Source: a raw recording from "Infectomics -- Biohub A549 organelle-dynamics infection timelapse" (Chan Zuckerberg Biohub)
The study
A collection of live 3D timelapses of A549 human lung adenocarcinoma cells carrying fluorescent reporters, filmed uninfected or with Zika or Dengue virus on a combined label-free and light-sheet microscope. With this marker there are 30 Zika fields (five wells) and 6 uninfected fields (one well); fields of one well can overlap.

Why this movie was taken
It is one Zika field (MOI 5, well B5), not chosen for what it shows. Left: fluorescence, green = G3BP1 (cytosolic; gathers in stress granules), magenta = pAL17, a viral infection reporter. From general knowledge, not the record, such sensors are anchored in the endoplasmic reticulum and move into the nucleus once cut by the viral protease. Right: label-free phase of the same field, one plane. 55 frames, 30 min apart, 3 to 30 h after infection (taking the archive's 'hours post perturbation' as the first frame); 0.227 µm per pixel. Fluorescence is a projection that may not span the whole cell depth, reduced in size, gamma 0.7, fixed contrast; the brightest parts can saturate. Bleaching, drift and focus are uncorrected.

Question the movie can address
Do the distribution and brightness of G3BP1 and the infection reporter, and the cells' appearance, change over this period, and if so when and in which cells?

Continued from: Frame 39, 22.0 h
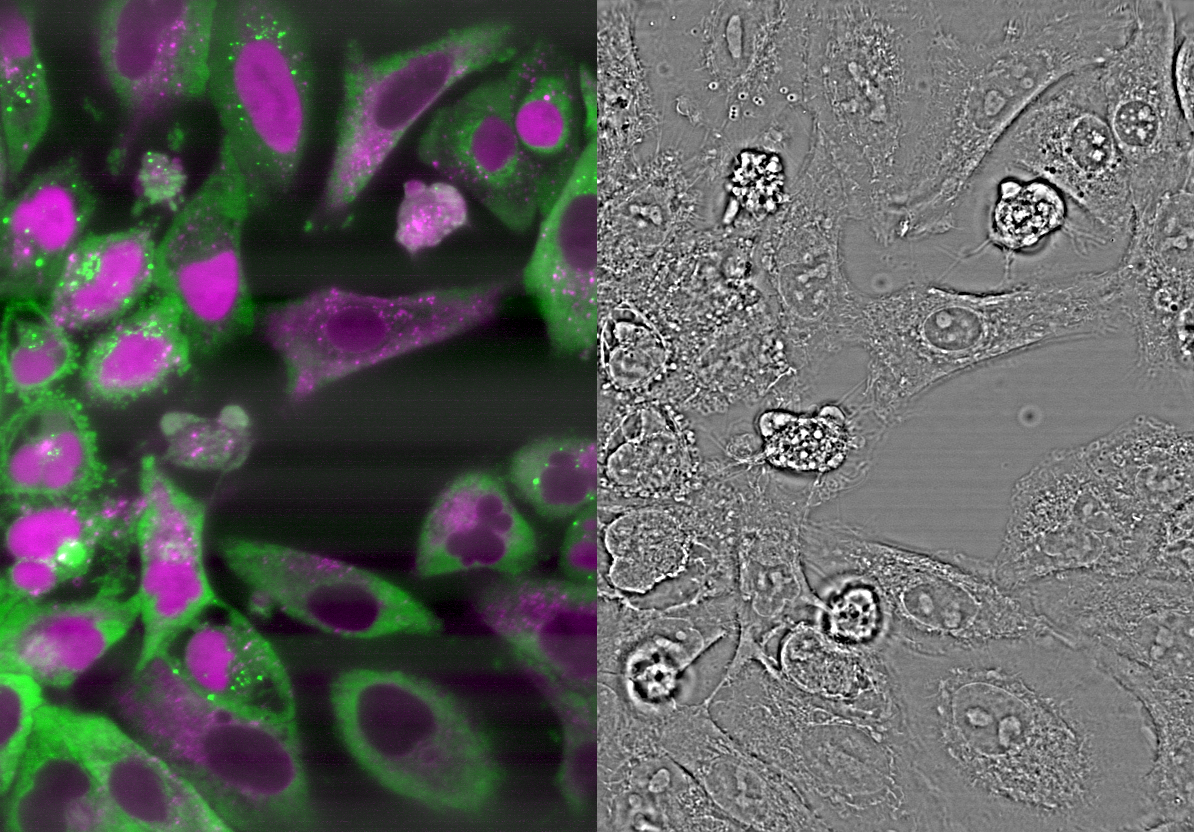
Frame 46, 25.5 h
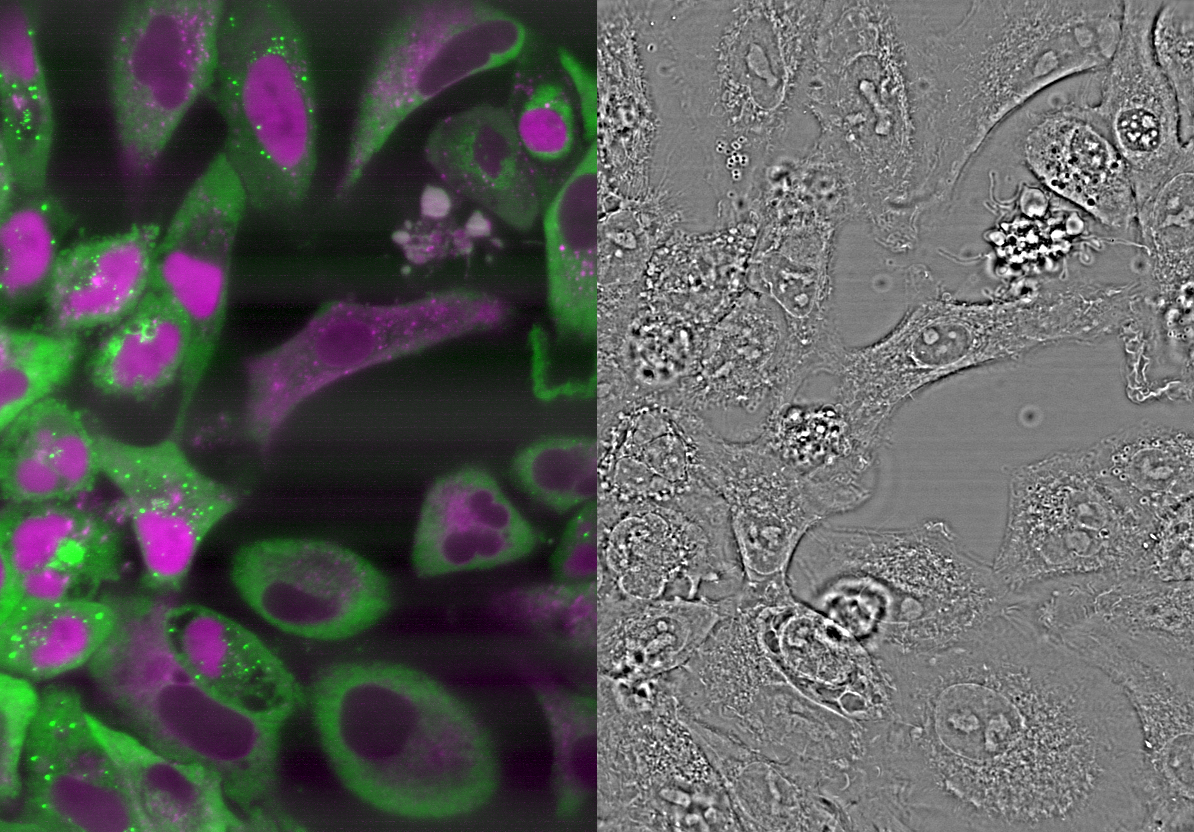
G3BP1 now condenses in the two cells whose nuclei had just filled with sensor, so here condensation follows probable protease activity. The slender cell has a few peripheral foci at 22.5 h; by 24.0 h they are scattered through its broadening cytoplasm, and they persist to 25.5 h. Its left neighbour gains scattered foci over the same period. Their persistence in well-spread cells suggests true condensates, either stress granules from translation stalled by viral RNA sensing or the small, round G3BP1 bodies that RNase L produces in A549 cells given double-stranded RNA (PMC10830107). Zika suppresses granule assembly, and only about a tenth of infected Huh7 cells had granules in one study (PMC6613768), so a block would be incomplete here. A lower-left cell also gains foci although its nucleus is fairly dim, so the order is not universal, unless cells overlap.

A sensor-positive cell at the left edge, with phase-rimmed spaces beneath its membrane, collapses into blebs between 23.0 and 23.5 h. The central corpse loses its fluorescence by 24.0 h while its body remains in phase, again suggesting membrane failure.

The lobed-nucleus cell and the large lower cell keep dim nuclei and smooth G3BP1, so infection is probably still uneven.

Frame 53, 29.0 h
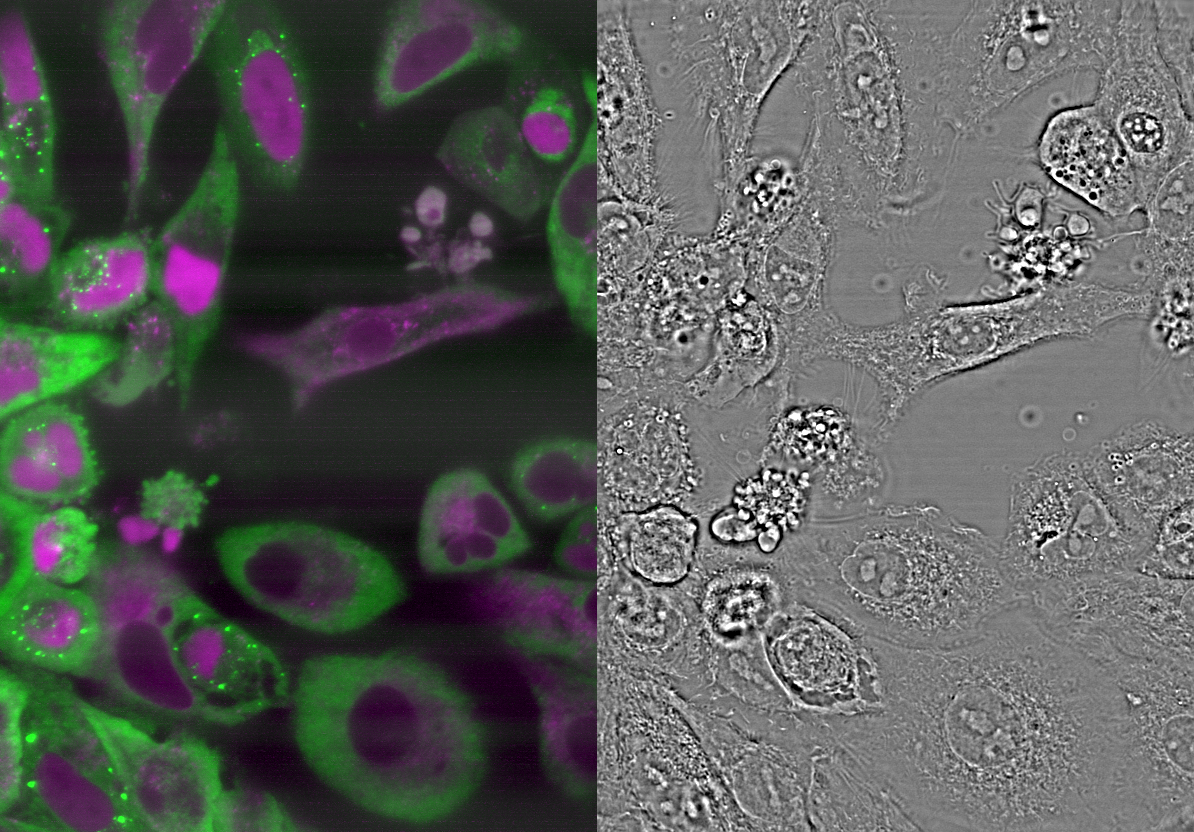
Three sensor-bright cells now fail, apparently by different routes. The left-hand cell with G3BP1 in its nuclear cleft pulls in its margins and rounds by 26.0 h. By 28.0 h it has lost most of both markers, and a faint, flattened body remains. Leakage through a ruptured membrane would explain this, so its death looks lytic, without the extensive blebbing seen in others.

The formerly slender cell keeps scattered foci and a bright nucleus to 28.0 h, collapses by 28.5 h, and by 29.0 h has separated into G3BP1-rich blebs and condensed sensor-rich lumps, probably nuclear fragments of apoptosis. It died about six hours after its nucleus filled and at least four after its foci spread, so granules did not prevent death. The cell with the compact G3BP1 mass keeps it to 28.5 h, then shrinks into a rounded, blebbing body.

The vacuolated cell survives with its foci, while several dim-nucleus neighbours stay spread with smooth G3BP1. This supports uneven infection, though bright nuclei and foci do not set a fixed time of death.

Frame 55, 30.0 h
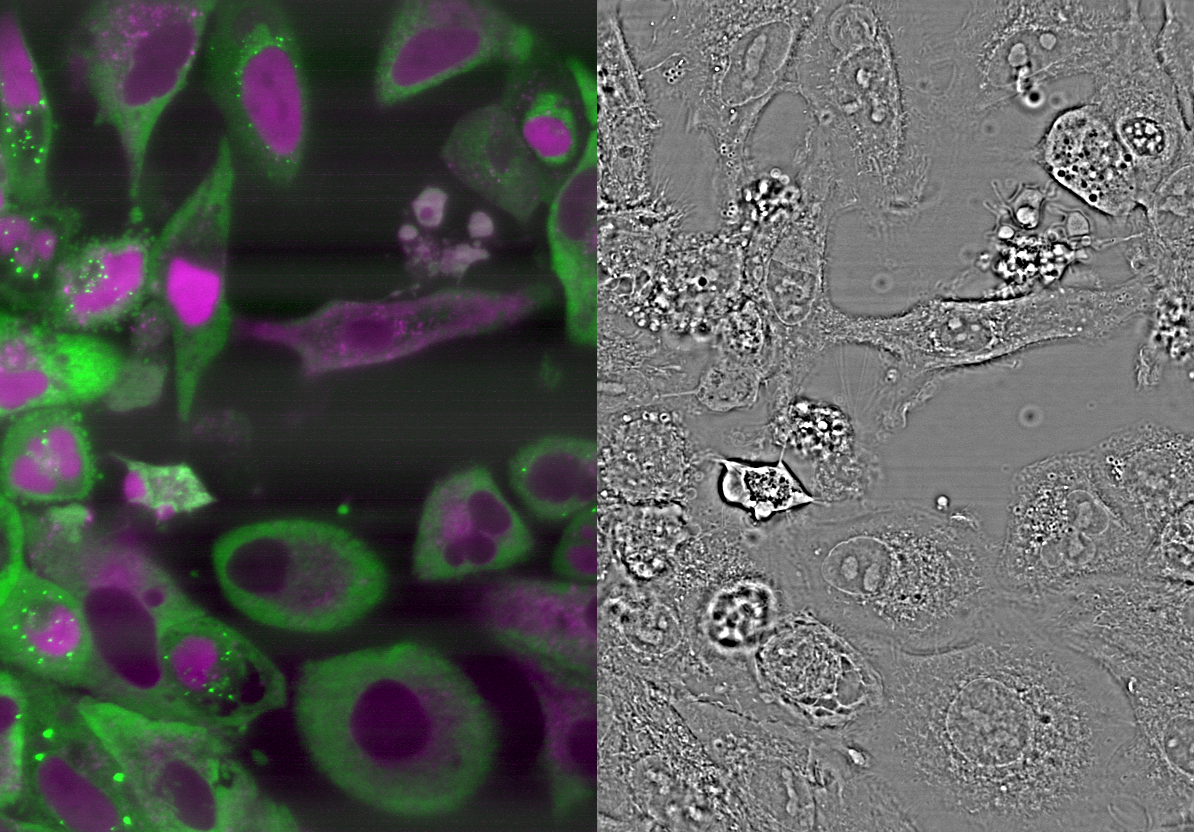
Death is moving into its leaky phase in one cell and its shrinking phase in another, and a third cell begins to fail. The cell that carried the compact G3BP1 mass, rounded and blebbing at 29.0 h, collapses by 29.5 h. By 30.0 h it has lost nearly all of both markers to a faint flattened remnant. Membrane rupture probably follows its blebbing within about an hour, so blebbing and lysis can be stages of one death and my contrast between separate routes was too firm. The formerly slender cell's blebs become spikes, then a compact, angular, phase-bright body whose sensor lumps shrink, probably as apoptotic contents condense or leak.

The upper-left cell at the frame edge loses about half of its nuclear sensor by 29.5 h, and its nucleus becomes irregular while G3BP1 foci remain. A leaking nuclear envelope or the start of death would do this. Nearby, another sensor-bright cell draws in its pointed margin. The vacuolated cell keeps its foci as its G3BP1-poor space widens, with a nucleus now dimmer than a few hours before. Dim-nucleus cells retain smooth G3BP1 to the end. Together the film links probable protease activity with death from 13.5 h, while G3BP1 foci remain variable and infection is not independently confirmed.

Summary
Zika RNA is translated at the endoplasmic reticulum, where the viral protease should release the membrane-anchored sensor into the nucleus. G3BP1 stays cytosolic unless stalled translation or viral RNA gathers it into foci. From 3 to about 9 h the cells migrated and divided, starting with an anaphase at 3.5 h, with smooth G3BP1 and mostly dim nuclei. Left and upper nuclei began to fill from about 9 to 10 h, alongside the strongest expressor's rise at 10.5 to 11 h, and many exceeded their cytoplasm by 12.0 h. G3BP1 foci became plausible at 11 to 12 h, vacuoles opened around some nuclei from 11.5 h, and patches formed beside nuclei from about 13 h. Death began at 13.5 h and continued to 30 h, usually by shrinkage and blebbing, often followed by loss of fluorescence. Two neighbouring nuclei filled between 20.5 and 22 h and their cytoplasm gained foci by 24 h; one of these cells died at 28.5 h. Dim-nucleus cells, mainly lower right, kept smooth G3BP1, and division of dim-nucleus cells continued to about 21 h.

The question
The movie answers this largely. Sensor distribution clearly changes: in the tall-nucleus upper cell the nucleus goes from 0.4 times its cytoplasm at 6.5 h to 1.9 at 12.0 h, 3.1 at 20.5 h and 3.8 at 30.0 h, while the large lower-right cell stays at 0.6 to 0.8. That contrast within one field argues against a global imaging change. Compact G3BP1 foci rise from none at 3 h to about 20 at 11 h and 70 to 90 from 15 h on, but only in a subset of cells, and they do not strictly follow nuclear sensor. Appearance changes through vacuoles from 11.5 h and death from 13.5 h. Total brightness is unreliable because of saturation, bleaching and cell thickness. In two uninfected fields from one well of the same experiment, cells grew crowded with dim nuclei, few foci and little death. Another Zika well showed the same nuclear filling and foci. This makes Zika the likely cause, but no infection stain identifies which cells were infected.

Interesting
1. A bright nucleus does not fix the time of death. The tall-nucleus upper cell and the cell beside the gap have had bright nuclei since about 12 h and remain spread at 30.0 h, the second with almost no foci, whereas two others died about six or seven hours after filling. Infected cells may differ in tolerance or viral load. Confidence is moderate to high for the pattern. Longer tracking, then staining for viral envelope protein and cleaved caspase-3, would test the cause.

2. Bright nuclei cluster on the left and upper side, while lower-right cells stay dim. Local spread, inheritance through division, uneven inoculum or reporter expression could explain this. I am confident of the pattern and unsure of the cause. Lineage maps across wells, with neutralising antibody added after entry, would separate spread from inheritance.

3. G3BP1 forms both scattered foci and patches in nuclear clefts. The foci could be stress granules or RNase L-dependent bodies, which A549 cells make in response to double-stranded RNA (PMC10830107), and the patches could be replication sites, where G3BP1 has been found with viral RNA (PMC6613768). Lobed nuclei are also common in uninfected cells, so the clefts alone are no evidence. Confidence is low to moderate. Double-stranded RNA, NS3 and eIF3 staining, cycloheximide, which should dissolve stress granules, and RNase L knockout cells would distinguish them.

